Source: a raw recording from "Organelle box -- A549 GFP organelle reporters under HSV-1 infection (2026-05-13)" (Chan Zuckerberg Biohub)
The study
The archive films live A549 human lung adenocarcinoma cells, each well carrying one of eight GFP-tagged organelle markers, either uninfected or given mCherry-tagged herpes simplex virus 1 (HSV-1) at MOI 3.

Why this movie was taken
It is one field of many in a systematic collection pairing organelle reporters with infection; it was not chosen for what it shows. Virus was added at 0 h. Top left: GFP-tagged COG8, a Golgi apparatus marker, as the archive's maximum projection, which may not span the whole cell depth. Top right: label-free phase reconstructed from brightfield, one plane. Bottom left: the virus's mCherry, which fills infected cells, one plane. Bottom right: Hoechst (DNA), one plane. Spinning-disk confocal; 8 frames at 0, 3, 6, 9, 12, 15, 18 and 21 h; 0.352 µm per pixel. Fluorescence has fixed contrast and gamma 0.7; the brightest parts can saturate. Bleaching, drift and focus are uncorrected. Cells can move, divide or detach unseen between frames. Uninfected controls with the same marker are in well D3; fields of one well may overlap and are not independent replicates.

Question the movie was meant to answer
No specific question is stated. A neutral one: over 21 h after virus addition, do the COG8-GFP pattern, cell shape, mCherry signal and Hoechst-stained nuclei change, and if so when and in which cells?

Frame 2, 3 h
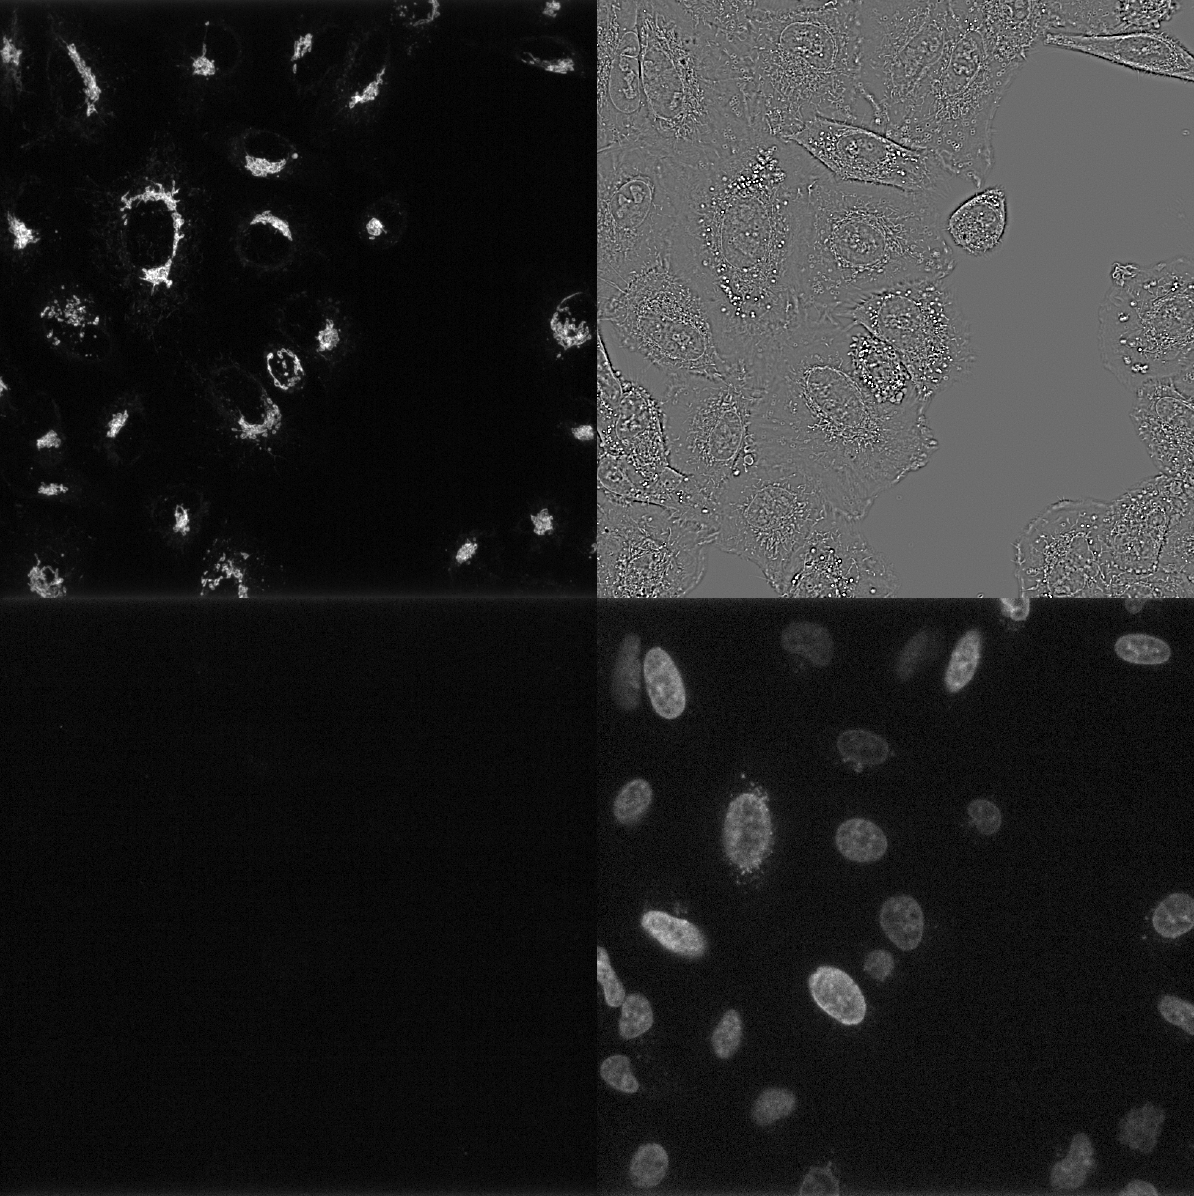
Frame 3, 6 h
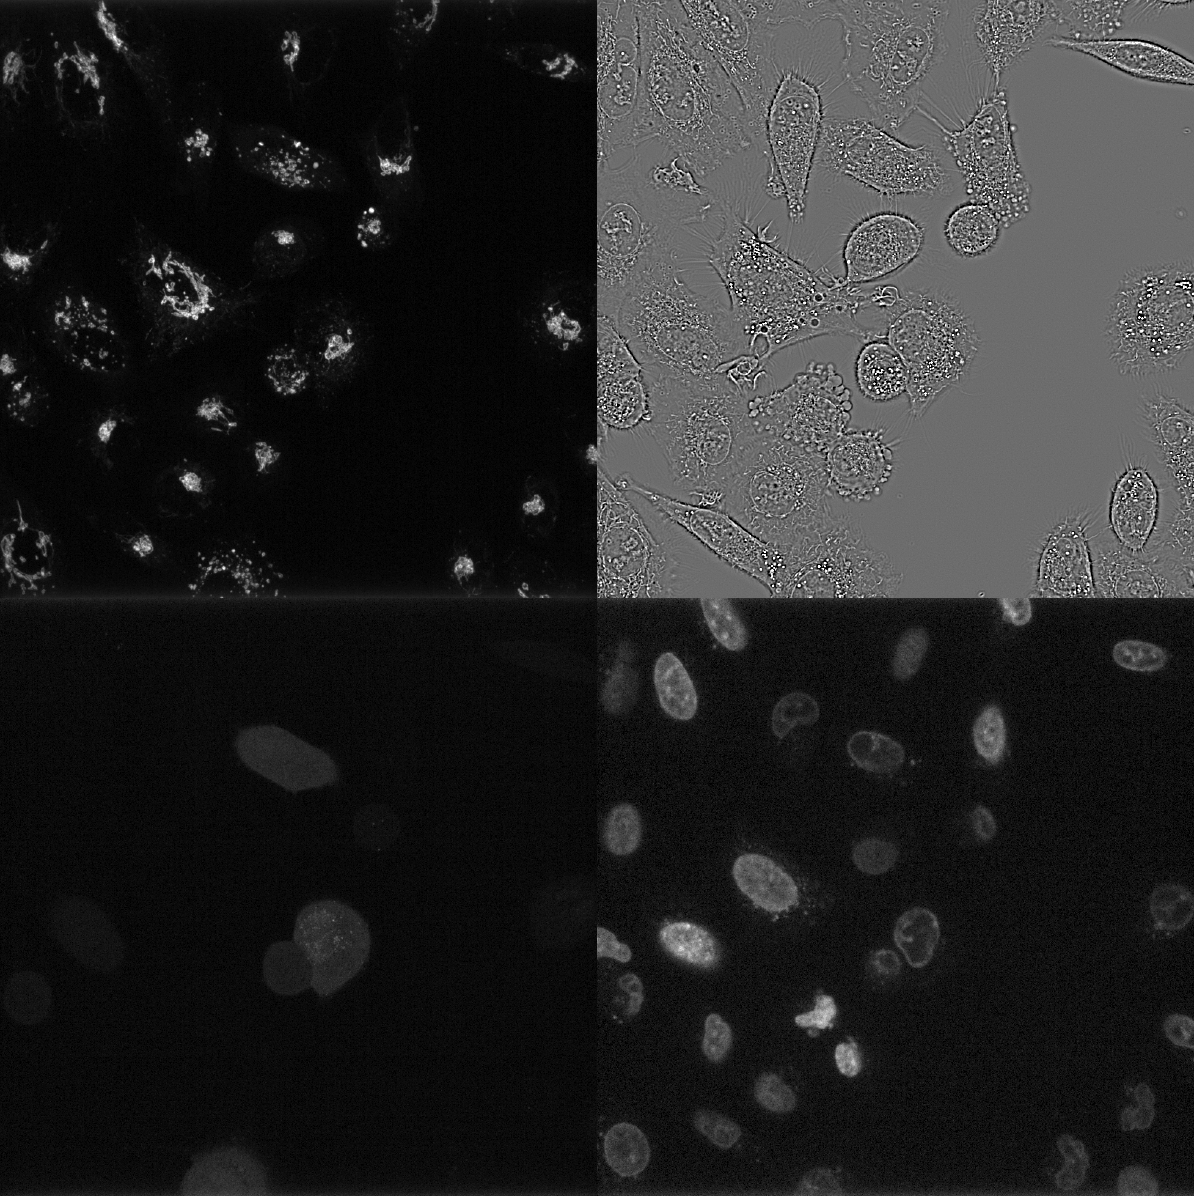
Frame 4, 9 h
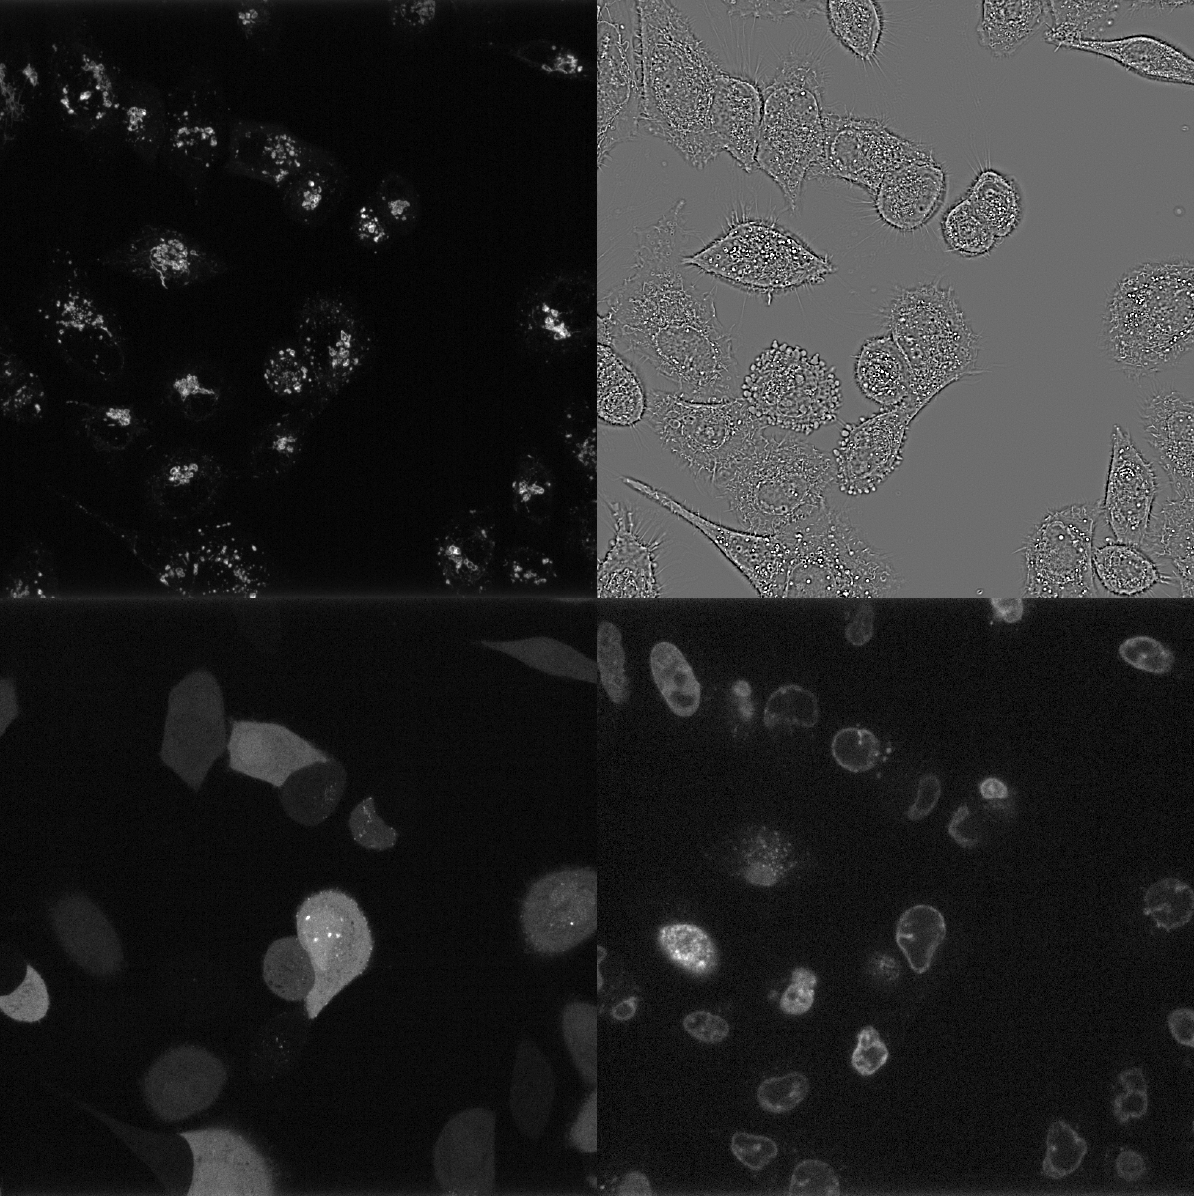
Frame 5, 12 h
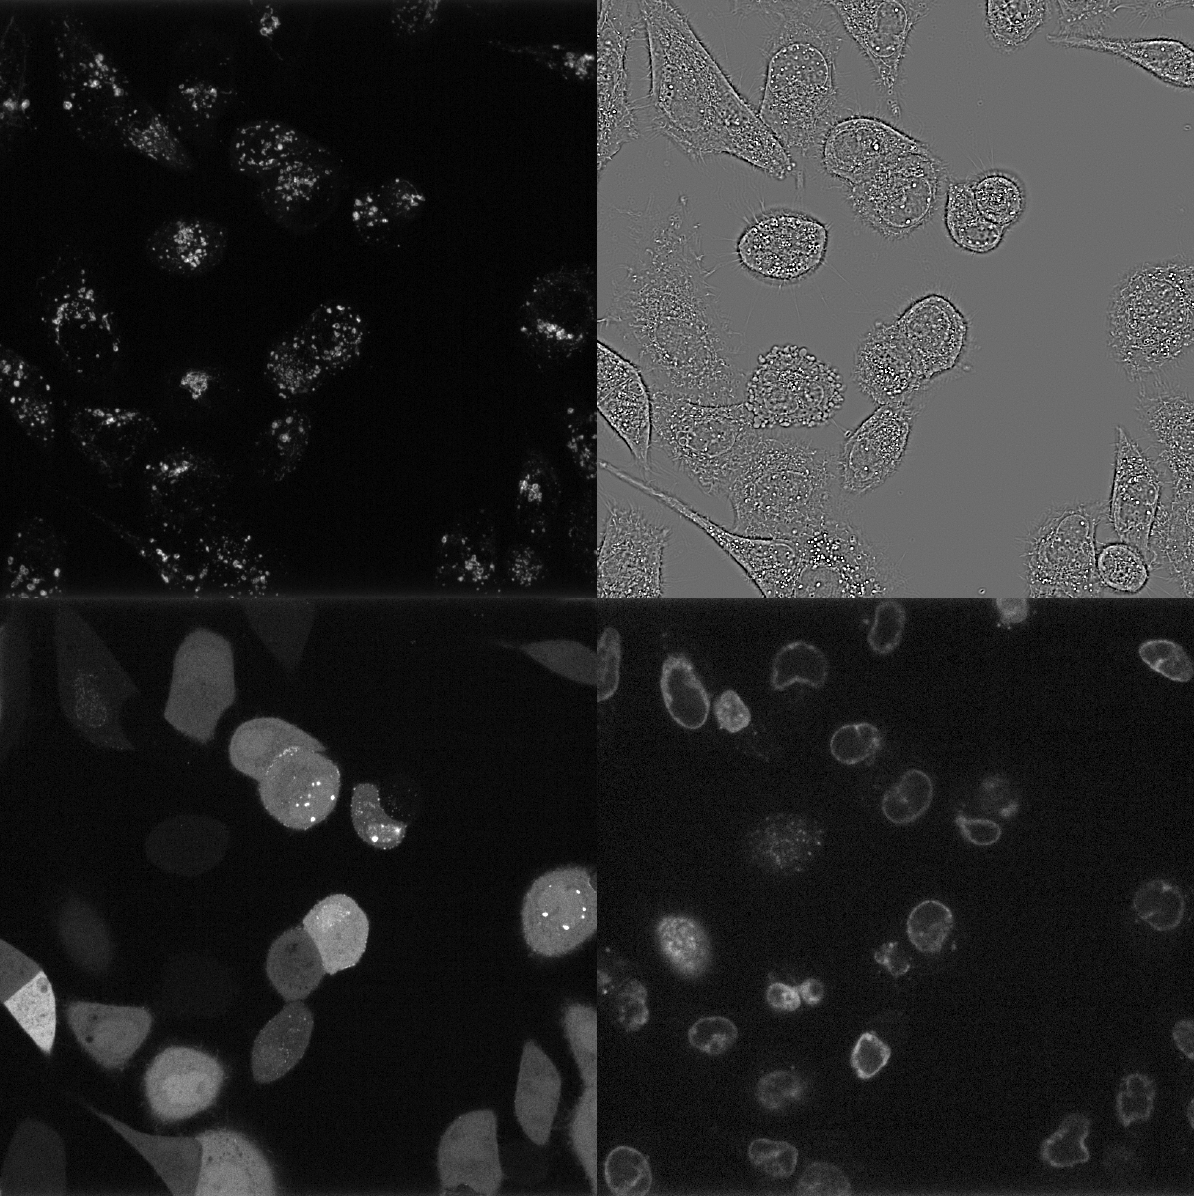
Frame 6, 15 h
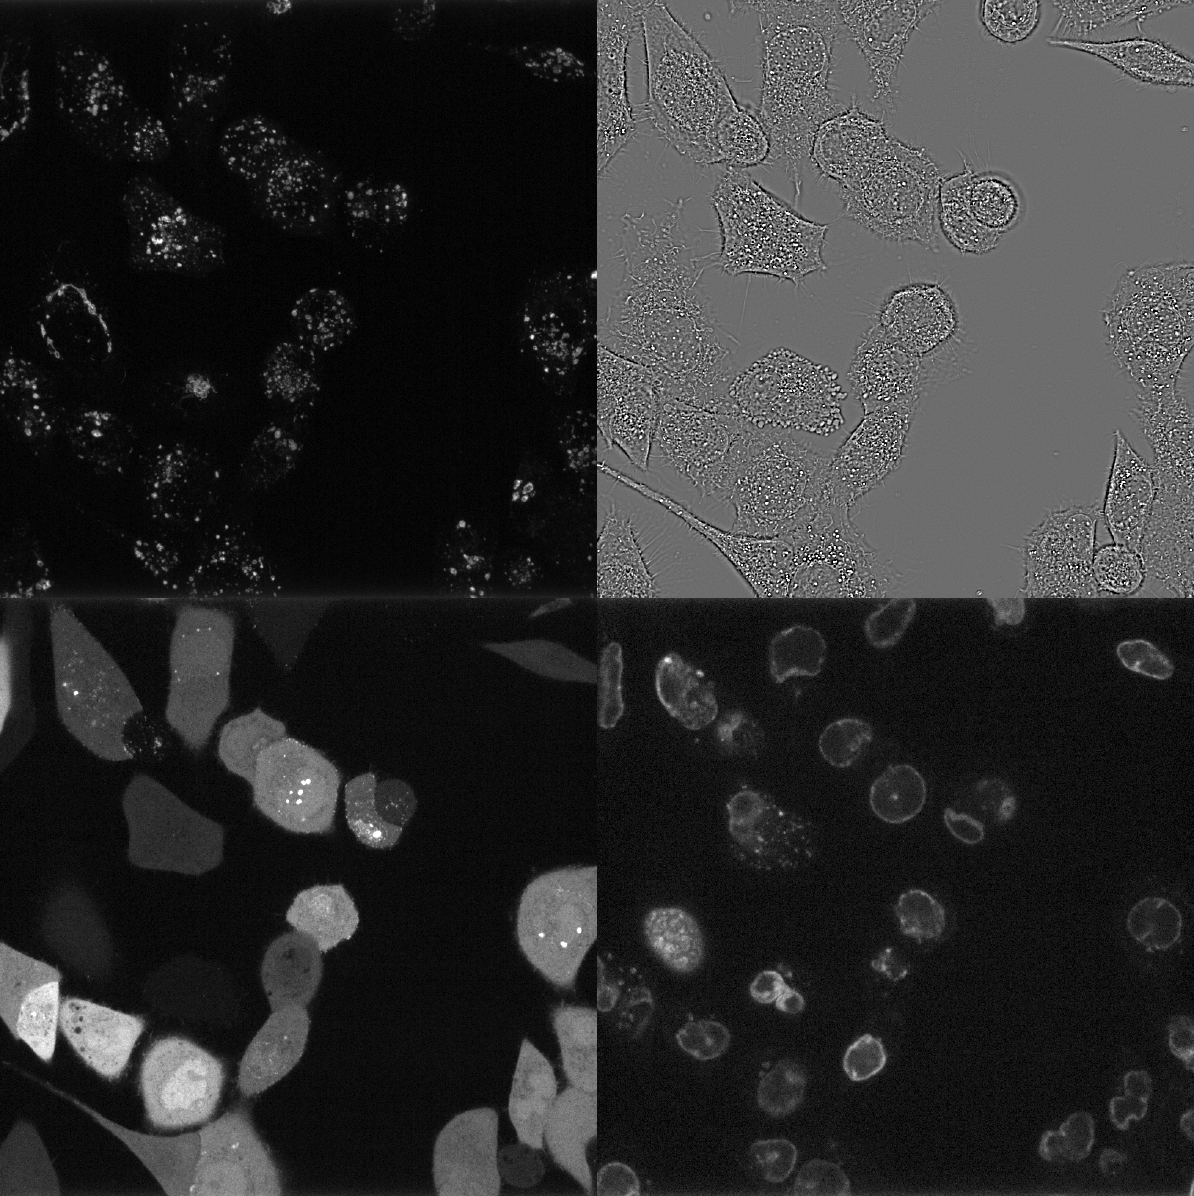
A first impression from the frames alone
One of the first faintly mCherry-positive cells never progresses, and its Golgi scatters, rejoins into a perinuclear arch, then breaks again. Frames: COG8 is scattered at 3-6 h, gathers at 9 h, forms a thin arch around most of the nucleus at 15 h and is a broken arc at 18-21 h. mCherry is already faintly visible at 6 h, then stays flat or slightly fades while later starters become many times brighter. Hoechst still fills the nucleus. Known: abortive or restricted HSV-1 infection occurs in some exposed cells. Inference: an early viral activity may have dispersed the Golgi, and stalling before replication may have allowed partial rebuilding, which would make Golgi dispersal reversible in infected cells. Normal ribbon remodelling in a cell with background signal remains possible.

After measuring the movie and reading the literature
Stalled herpes infection: one scattered Golgi partly rebuilds
In one herpes-exposed cell that lit up early but stayed dim, the Golgi broke into dots and then partly re-formed a curved ribbon round the nucleus, which none of the other 20 infected cells picked out for a closer look did.

What is missing comes first. Nothing here stains viral replication, antiviral signalling or microtubules, and there is one cell. The test that could be run, whether other stalled cells also rebuild, came out against a general claim: of 30 infected cells followed from 9 to 21 h, two did not brighten, and only one rebuilt its Golgi.

HSV-1 normally takes the Golgi ribbon apart as infection advances. Here the share of COG8 in small objects rises with mCherry, from a median of 0 to 0.36, while DNA retreats to the nuclear rim.

The cell singled out departs from that course. It has a ribbon at 0 h, dots at 3-6 h, a looser gathering at 9 h, dots again at 12 h, a thin arch round the nucleus at 15 h, and a broken arch at 18-21 h. Its dots at 6 and 12 h exceed all 365 control cell-frames; at 3 h they do not. The late arch resembles ordinary large control cells. The 9 h gathering depends on threshold. A permissive rule flagged 21 infected tracks; seen side by side, only this one has a continuous arch.

Its mCherry is real: it appears at 6 h, triples by 9 h, then stays near 0.04 for 12 h. DNA fills the nucleus throughout. The first reader's "never progresses" is right only after 9 h.

Restricted infection is the best reading. That the virus scattered the Golgi, and that stalling let it recover, is inference. Scatter was visible at 3 h, before any mCherry, an order found in 5 of 40 tracks, so an unrelated event is a serious rival. An early viral activity is possible, since ICP0 is reported to dismantle microtubules. The other non-rising cell kept dots but had a crescent nucleus, so it is not a matched case; a third dim cell never lost its compact Golgi.

Could processing have made it? Dimming or blurring controls did not create dots. The maximum projection could hide links or overlay strands, so the arch's continuity is not proven, and single-plane mCherry may read low.

Three other infected fields, all from the same well, gave no second case. Abortive HSV-1 infection (nearest, PMC6570482) and HSV-1 Golgi fragmentation (PMC5572415) are known. What is left as new is one living cell whose scattered Golgi partly relinked while its reporter stayed flat. Imaging every 10-15 min over all 15 fields, then staining for ICP0, ICP8 and tubulin, would decide it.

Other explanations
1. Ordinary ribbon remodelling or a non-viral event in a large flat cell, infection incidental (~30%). For: scatter precedes mCherry; rings, arches and broken arches are normal in large control cells; isolated control cells reach small-object fraction 0.15 at 3 h, like the target's 0.16. Against: its 6-12 h dots exceed every control cell-frame, and 0 of 37 control tracks cycles.
2. Slow infection, Golgi change within its natural variation (~20%). For: dim levels form a continuum; two other dim cells show two different Golgi fates. Against: no net mCherry rise over 12 h, and filled chromatin.
3. Mitotic or failed-division dispersal (~5%). For: control mitotic cells show dots. Against: interphase nucleus in every frame and dots until 12 h.
4. Imaging artefact (~5%). Projection: GFP is a maximum projection that may not span the cell, so pieces may be linked out of range and an arch may be overlap of separate strands; dot-versus-ribbon contrast is sharp within one cell, but true continuity is untested. mCherry and Hoechst are single planes, so brightness may be underestimated, and Hoechst softens at 18-21 h. Dimming controls to 0.33 or blurring them did not create dots (maximum 0.20 and 0.10). Three-hour sampling can hide further cycles.
5. Wrong cell at 0 h: blurred nucleus, ~28 px shift to 3 h; unambiguous from 3 h.

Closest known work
Nearest, opened in passages: PMC6570482, live ICP4-YFP HSV-1 imaging and scRNA-seq; variable onset and rate, rare abortively infected cells. Same: restricted single cells. Differs: no Golgi in the passages found.
PMC10374626: defines a low-expression class from abortive infections; A549 among its lines. Differs: no Golgi time course.
PMC5572415: HSV-1 fragments the Golgi in neurons through Src/Dyn2 and cites earlier work in Vero and HEp-2. Differs: prevention by inhibitor, not recovery in a living cell.
PMC2882321: ICP0 dismantles microtubules in the early phase; a candidate mechanism only.
PMC3416809: gro29 mutant cells survive HSV-1 and divide. Differs: mutant line, late block.
Not opened: PMC9262197, PMC6992570, PMC13548010.
Left as new: one live cell with stalled reporter whose scattered Golgi partly relinks.

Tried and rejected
An automatic scatter-then-rejoin rule flagged 21 of 76 infected and 0 of 37 control tracks. Viewed in full, the target is the only one with a continuous arch; the other 20 are puncta, some swollen, crowded or dimming. Two (C3_12, near x 335, y 263 and x 110, y 277) show lines of beads or short strands at 12-18 h beside neighbours; inspected with mCherry and Hoechst, their nuclei are rim-patterned and no perinuclear arch forms. The rule is therefore not specific, and 21 is not used as repetition.
Low mCherry plus high centre/rim at 21 h (mCherry 0.01-0.06, ratio >=1.5) gives 2 of 78 nuclei: the target and a late-starting cell whose Golgi never scattered. The ratio can mislead: it scored 1.84 in the crescent nucleus of the other non-rising cell. A dim C3_2 cell was rejected: mCherry kept rising and DNA was in clumps. Glare, dimming and blur were tested and rejected.

